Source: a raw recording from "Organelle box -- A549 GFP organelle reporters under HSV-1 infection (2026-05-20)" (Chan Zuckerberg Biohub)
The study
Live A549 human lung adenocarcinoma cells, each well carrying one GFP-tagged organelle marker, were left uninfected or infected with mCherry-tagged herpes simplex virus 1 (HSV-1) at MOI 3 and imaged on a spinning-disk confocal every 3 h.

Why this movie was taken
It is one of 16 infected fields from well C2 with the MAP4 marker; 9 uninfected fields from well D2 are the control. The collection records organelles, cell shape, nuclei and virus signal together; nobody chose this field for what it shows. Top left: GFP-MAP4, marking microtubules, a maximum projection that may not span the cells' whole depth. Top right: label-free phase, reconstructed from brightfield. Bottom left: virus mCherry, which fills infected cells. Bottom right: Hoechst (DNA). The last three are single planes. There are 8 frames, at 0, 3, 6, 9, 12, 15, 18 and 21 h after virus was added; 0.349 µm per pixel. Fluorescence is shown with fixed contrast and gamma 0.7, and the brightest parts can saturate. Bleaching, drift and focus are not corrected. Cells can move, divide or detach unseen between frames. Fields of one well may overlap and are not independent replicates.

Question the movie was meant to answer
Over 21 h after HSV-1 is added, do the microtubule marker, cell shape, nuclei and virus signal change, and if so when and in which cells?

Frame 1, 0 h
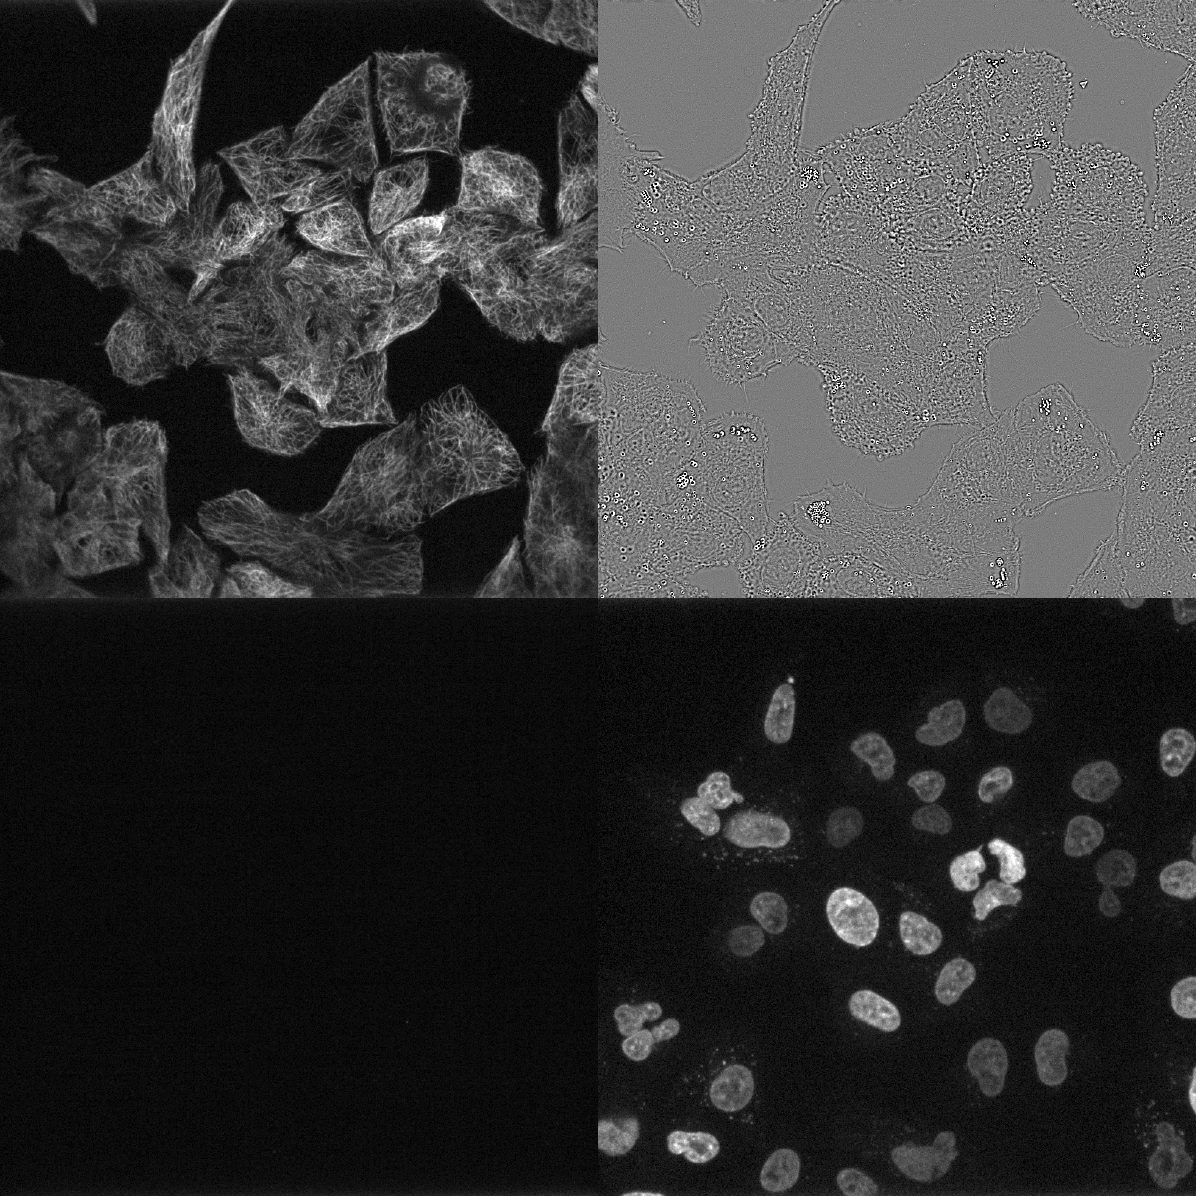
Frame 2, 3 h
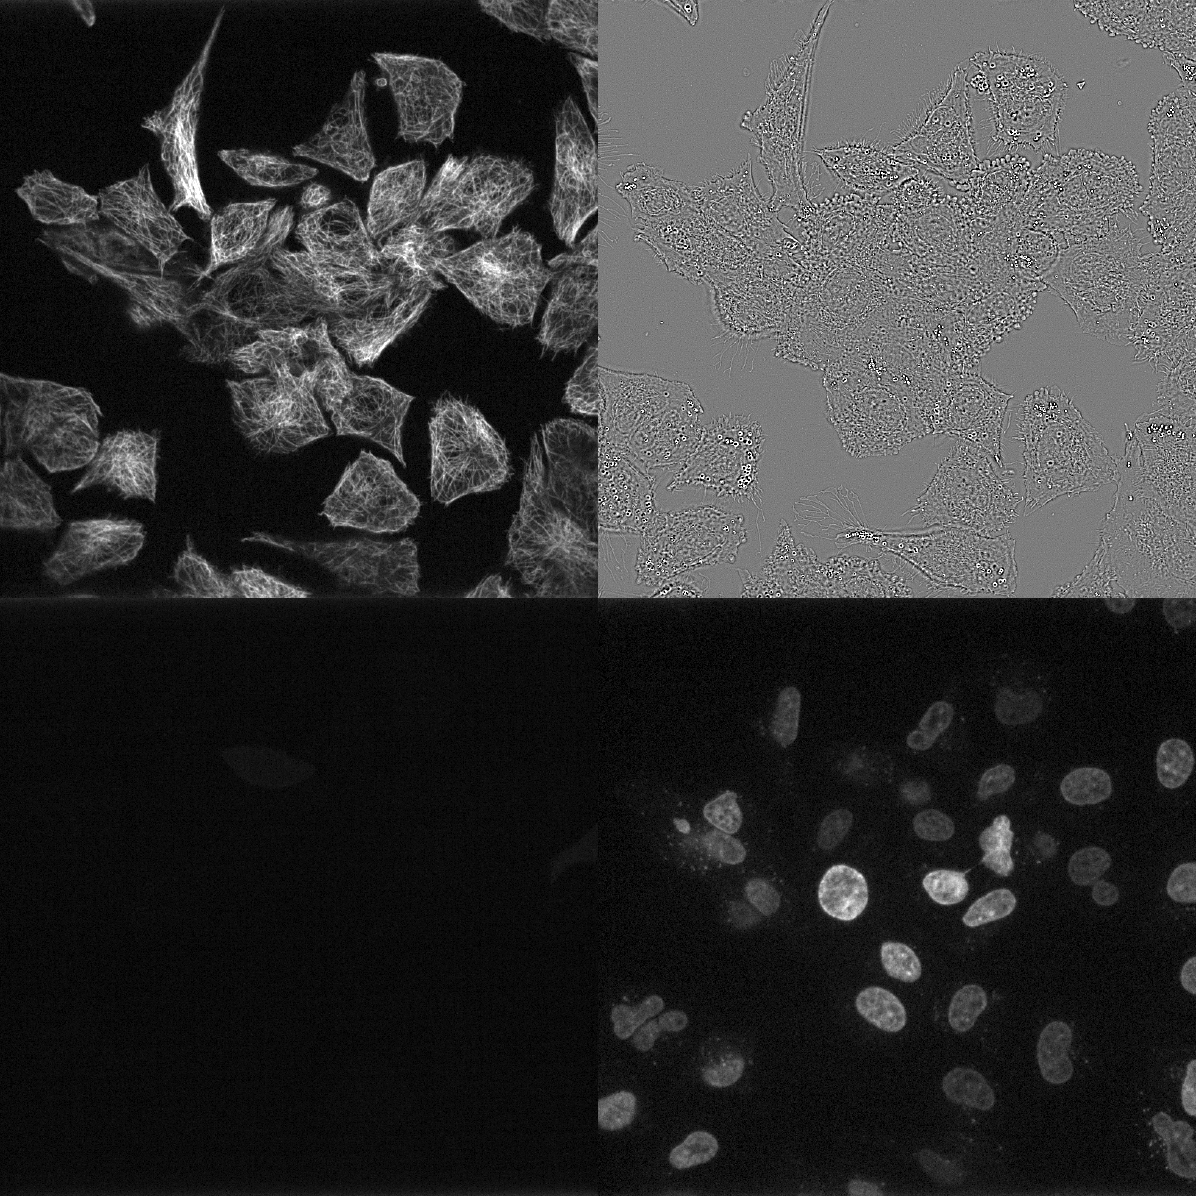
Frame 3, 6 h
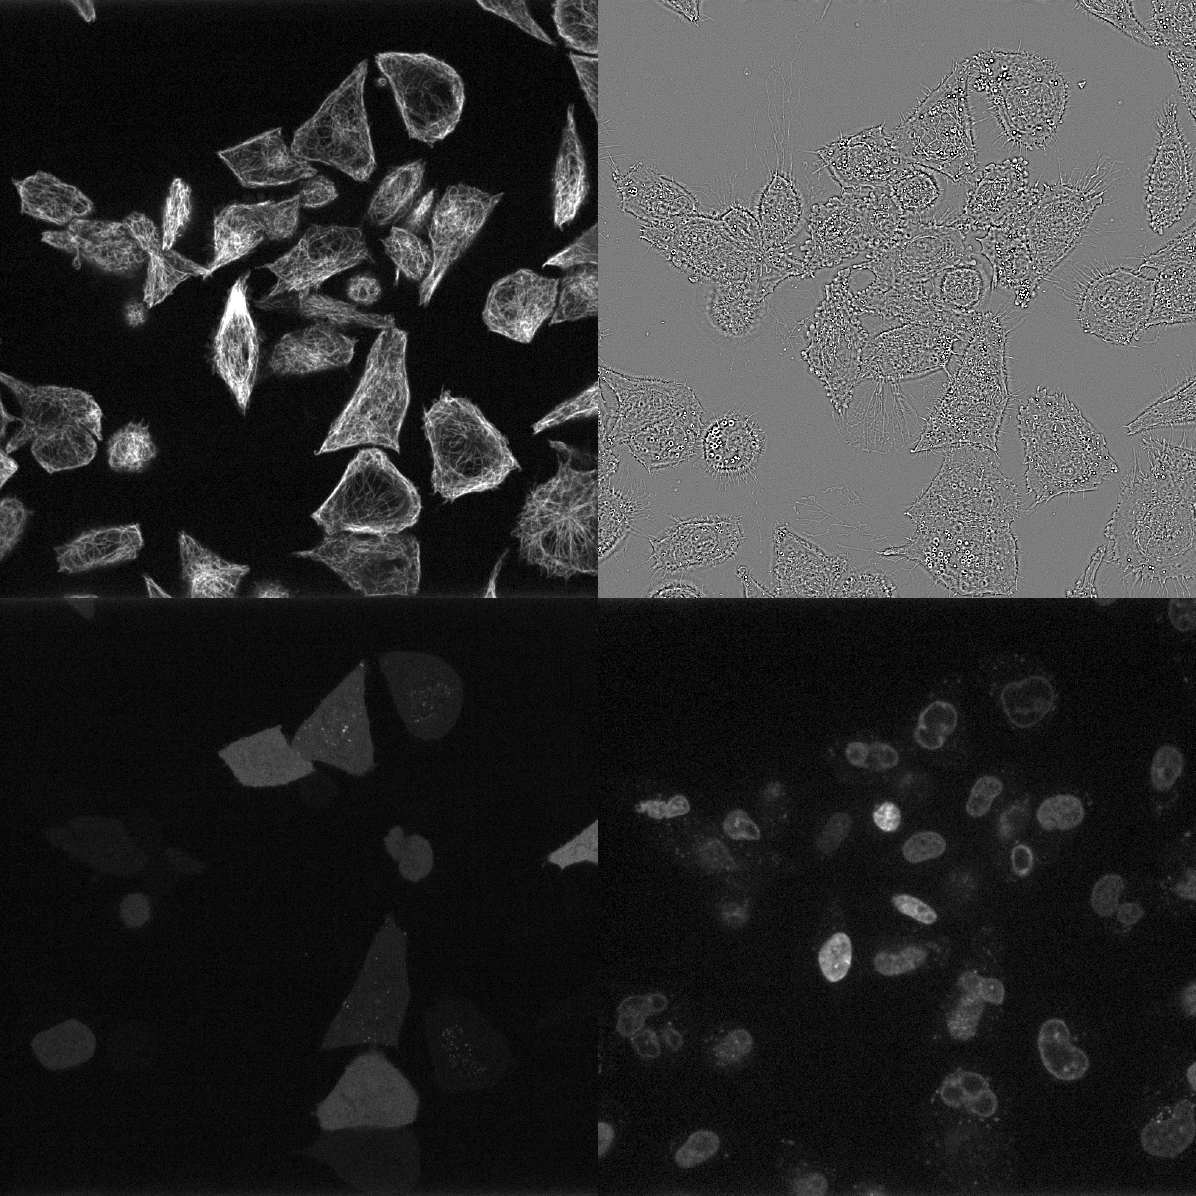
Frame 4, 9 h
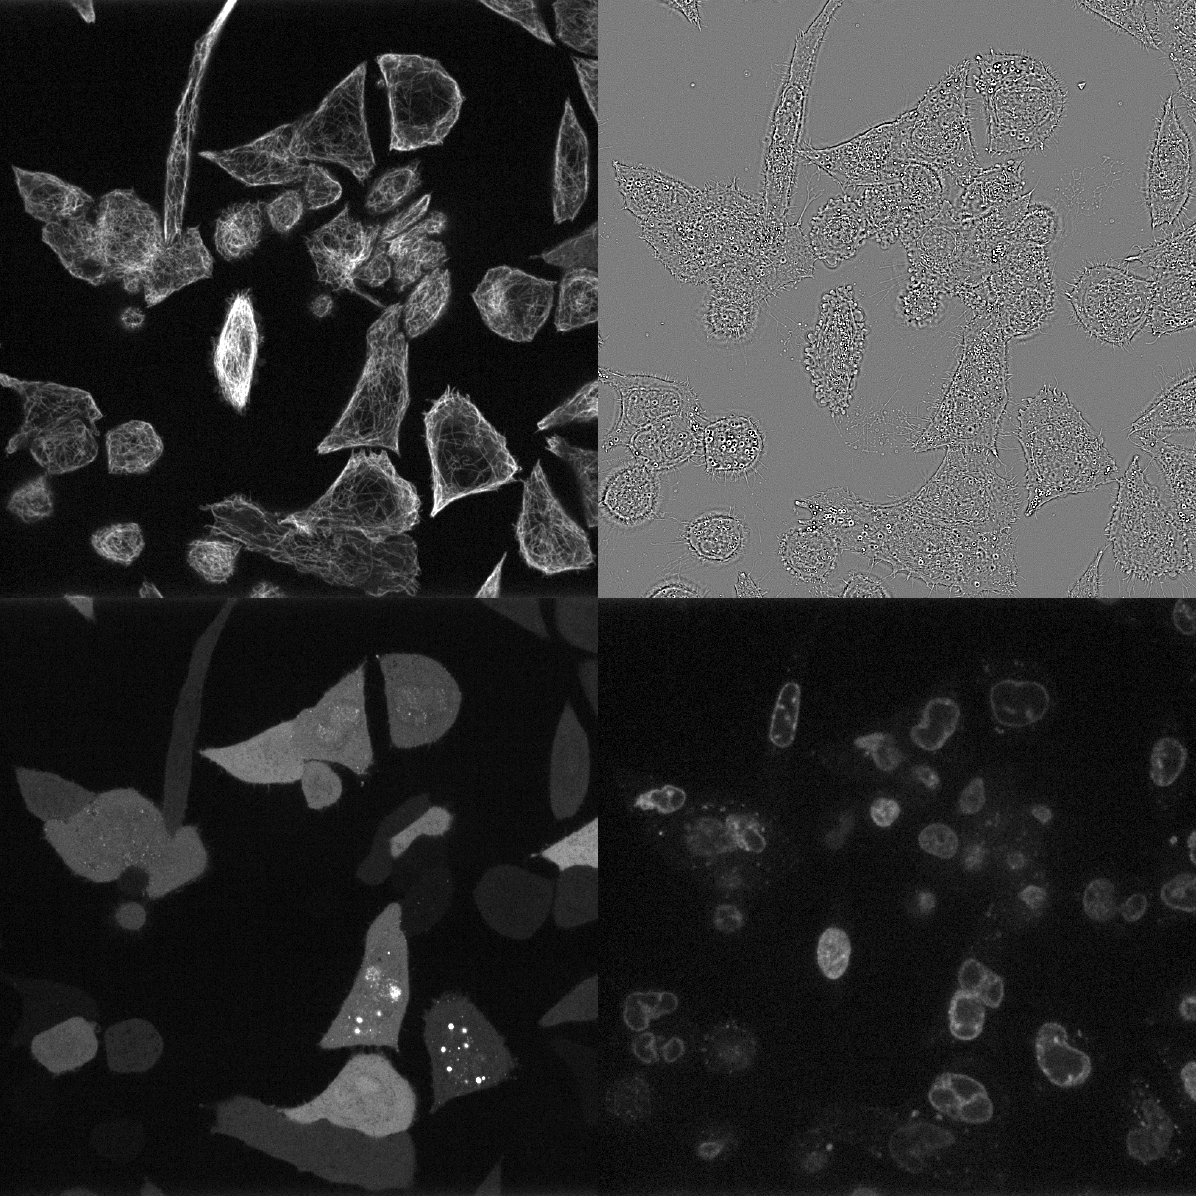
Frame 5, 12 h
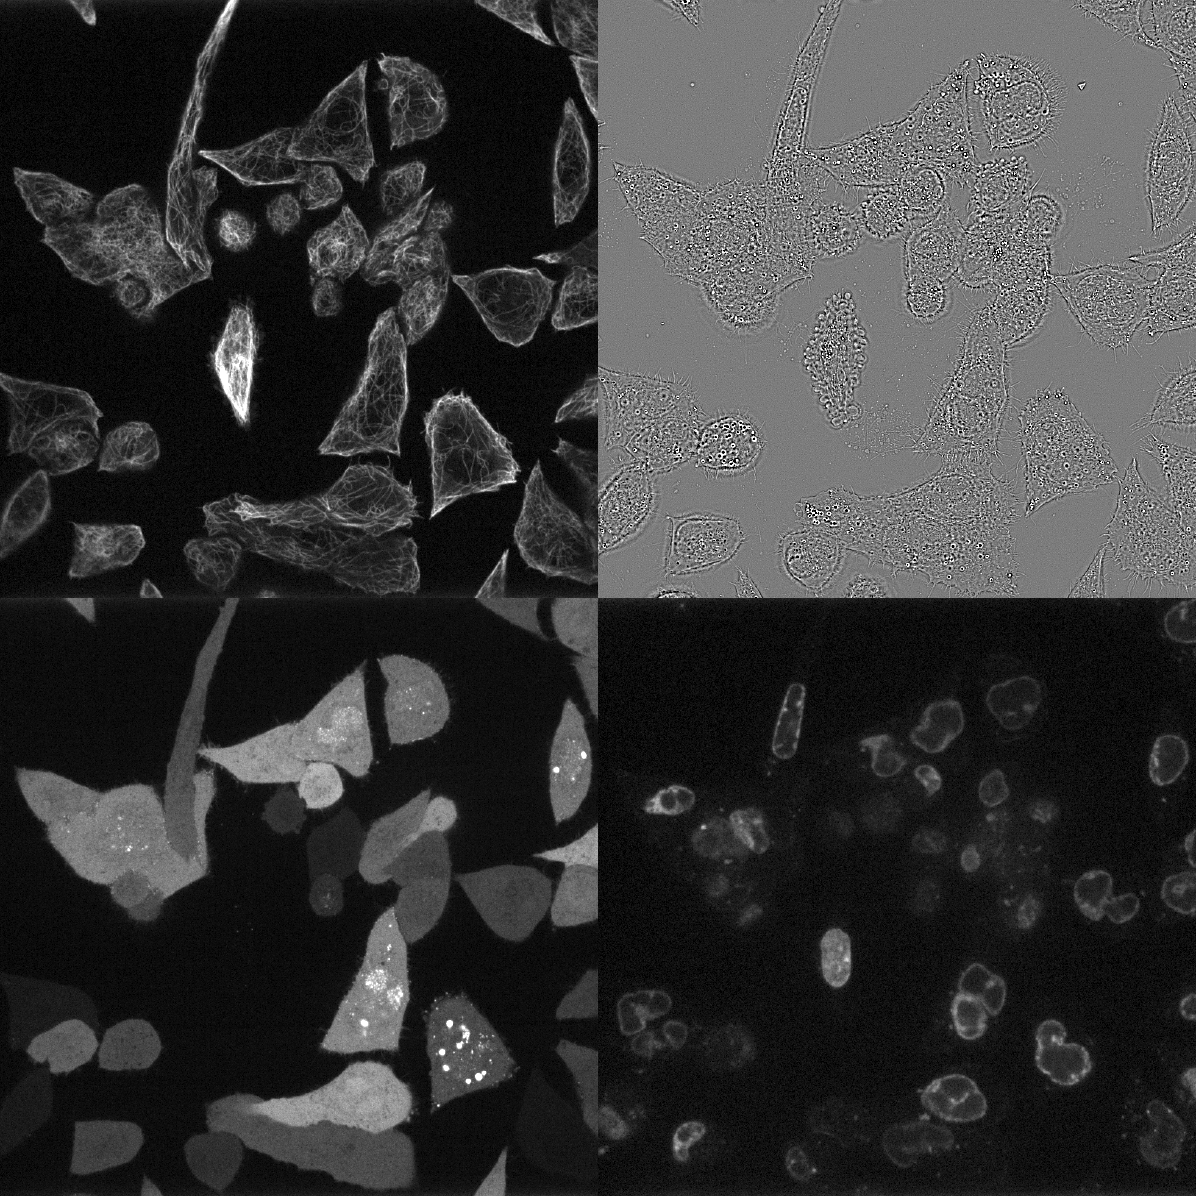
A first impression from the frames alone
Contraction before detectable virus expression, then re-spreading at about the time the reporter switches on. Seen: cells pull apart at 3-6 h when only two to about a dozen have mCherry, and the most contracted cells are often dark. The elongated cell shrinks to a spindle, then by 9 h is long again along its old path and shows its first faint mCherry. Several compact dark cells do the same by 12 h. The notes report that uninfected fields do not contract. Inference: an early response to entry or inoculum raises tension or weakens adhesion, and a viral product made around reporter onset may relieve it. This is the reverse of a cytopathic effect that simply builds with expression. Simple recovery with time, unrelated to expression, is the main alternative.

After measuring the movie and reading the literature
Cells shrink before virus glow; some re-spread
In four fields of one infected well, lung cells given herpes simplex virus pulled in and separated within 3 to 6 hours, mostly before the virus's red marker was clearly visible, and a minority later stretched out again, though at least one did so before any marker could be detected.

What cannot be tested comes first. There is no virus-free or inactivated inoculum, no inhibitor and no sampling finer than 3 h, so the cause of either contraction or re-spreading is untested.

Contraction is seen in 4 of 4 infected fields, all from one well. In the main field the area covered by microtubule signal falls from 0.64 to 0.52 to 0.39 at 0, 3 and 6 h. mCherry is at most barely visible in a few cells at 3 h and covers 19-46% of cell area at 6 h. Phase shows gaps and retraction fibres, so this is a shape change and not a projection effect. Two of two uninfected fields stay flat in phase through 9 h, apart from single rounded cells, but they are denser, and one shows narrow gaps at 6 h.

Re-spreading belongs to a minority. Field area recovers by 1-2 percentage points in 2 of 4 fields and falls in 2. The named elongated cell is a clear case: 71, 29 and 98 µm at 3, 6 and 9 h, with red near 25 grey levels at 9 h. It returns over ground where it had left fibres; that the fibres guide it is inference.

The alignment to expression is mixed. With GFP-only masks, dark-to-dark intervals have a median area ratio of 0.91 (n=16, from 8 tracks) and onset intervals 1.09 (n=25), nominal P=0.016. At 9-15 h, 8 of 9 dark-to-dark intervals shrink. Against this, only 7 of 25 onset intervals grow by more than 20% and 8 shrink; at 6-9 h the classes do not differ; and in 25 tracks the time of smallest area does not follow onset. Most tellingly, a C2_10 cell makes the same return, 43 to 75 µm at 6-9 h, with no detectable red until 12 h. Detectable reporter is therefore not required. Viral proteins may precede visible mCherry (ICP4 appears by 2 h in other cell types), so a viral cause is not excluded. Recovery with time, or healthier cells both spreading and expressing earlier, fit at least as well.

The record has no paper. The nearest paper opened shows contraction then re-spreading under vaccinia's F11 protein; vaccinia volume cycles are also known. I did not find this for HSV-1 in the searches made. What is left as new is a possible HSV-1 case of a known behaviour, from one well, with its link to expression unproven.

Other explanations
1. Viral product made near onset relieves tension, about 20%. For: pooled contrast and 7/25 onset intervals growing more than 20%. Against: 8/25 shrink, no class difference at 6-9 h, and the C2_10 cell that returns with no detectable red until 12 h. A lag between viral proteins and visible mCherry could save it.
2. Recovery with time, unrelated to expression, about 40%. For: no class difference at 6-9 h, and the C2_10 cell. Against: 8 of 9 dark-to-dark intervals at 9-15 h shrink.
3. Common cause, about 30%: cells in better condition both spread and express earlier. Fits the pooled contrast; untested.
4. Tracking or mask error makes the pooled contrast, about 10%. For: repeated and merged tracks (one merged C2_10 track gives 4 of 16 dark intervals), n small. It does not explain the hand-followed cells.
Separate question, cause of contraction: inoculum, medium change or handling is not excluded, because no mock inoculum is described.

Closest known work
PMC5425256 (opened in passages), nearest: vaccinia F11 makes HeLa cells contract and bleb, maximum near 3 h 40 min, then re-spread as F11 falls. Same: early contraction then re-spreading. Different: another virus, and contraction there follows expression of a known viral protein. Left as new: only the case in HSV-1-infected A549 cells, and its loose timing relative to the reporter.
PMC6249643 (opened in passages): vaccinia-infected HeLa cells shrink and recover in phases; for HSV-1 the passages read give a late refractive-index rise and no shrink/recover cycle.
PMC13011426 (opened by keyword): ICP4 protein detected by 2 h in several cell types, none of them A549; no shape recovery found in the passages returned.
Not opened, abstracts or openings only: PMC10165398 and PMC7614879 (rounding with retraction fibres; fibres as a memory of interphase shape), PMC8310316 and PMC7948757 (live imaging of cytopathic effect, HSV-1 reporter), PMC8500954 (HSV-1 and cytoskeleton in trabecular meshwork cells). Whether these show the behaviour is unchecked.

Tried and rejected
Phase-texture area: almost flat in infected fields where gaps plainly open, so it failed its positive control; controls were judged by eye. GFP area in controls at 0-3 h: rejected, out of focus (0.533 then 0.009 in D2_4). Pixel gain by red class: rejected, edges of bright cells fall into the faint class. First cell-pair run used red to help draw the mask, inflating onset area; redone with GFP only, which lowered the 12-15 h onset median from 1.56 to 1.29. At 3-6 h the order of dark and onset medians reverses with threshold (0.93/0.83 at 22, 0.80/0.96 at 26), so nothing is claimed there.
Projection and display: GFP is a maximum projection that may miss thin edges, and dimming can shrink a mask, so modest area ratios could be affected. Gaps, fibres and both elongated cells are also seen in single-plane phase, so those are not projection effects. mCherry is one plane with a black point and gamma 0.7, so 'dark' means not detected, not uninfected. Sampling every 3 h can hide the order of events within an interval.

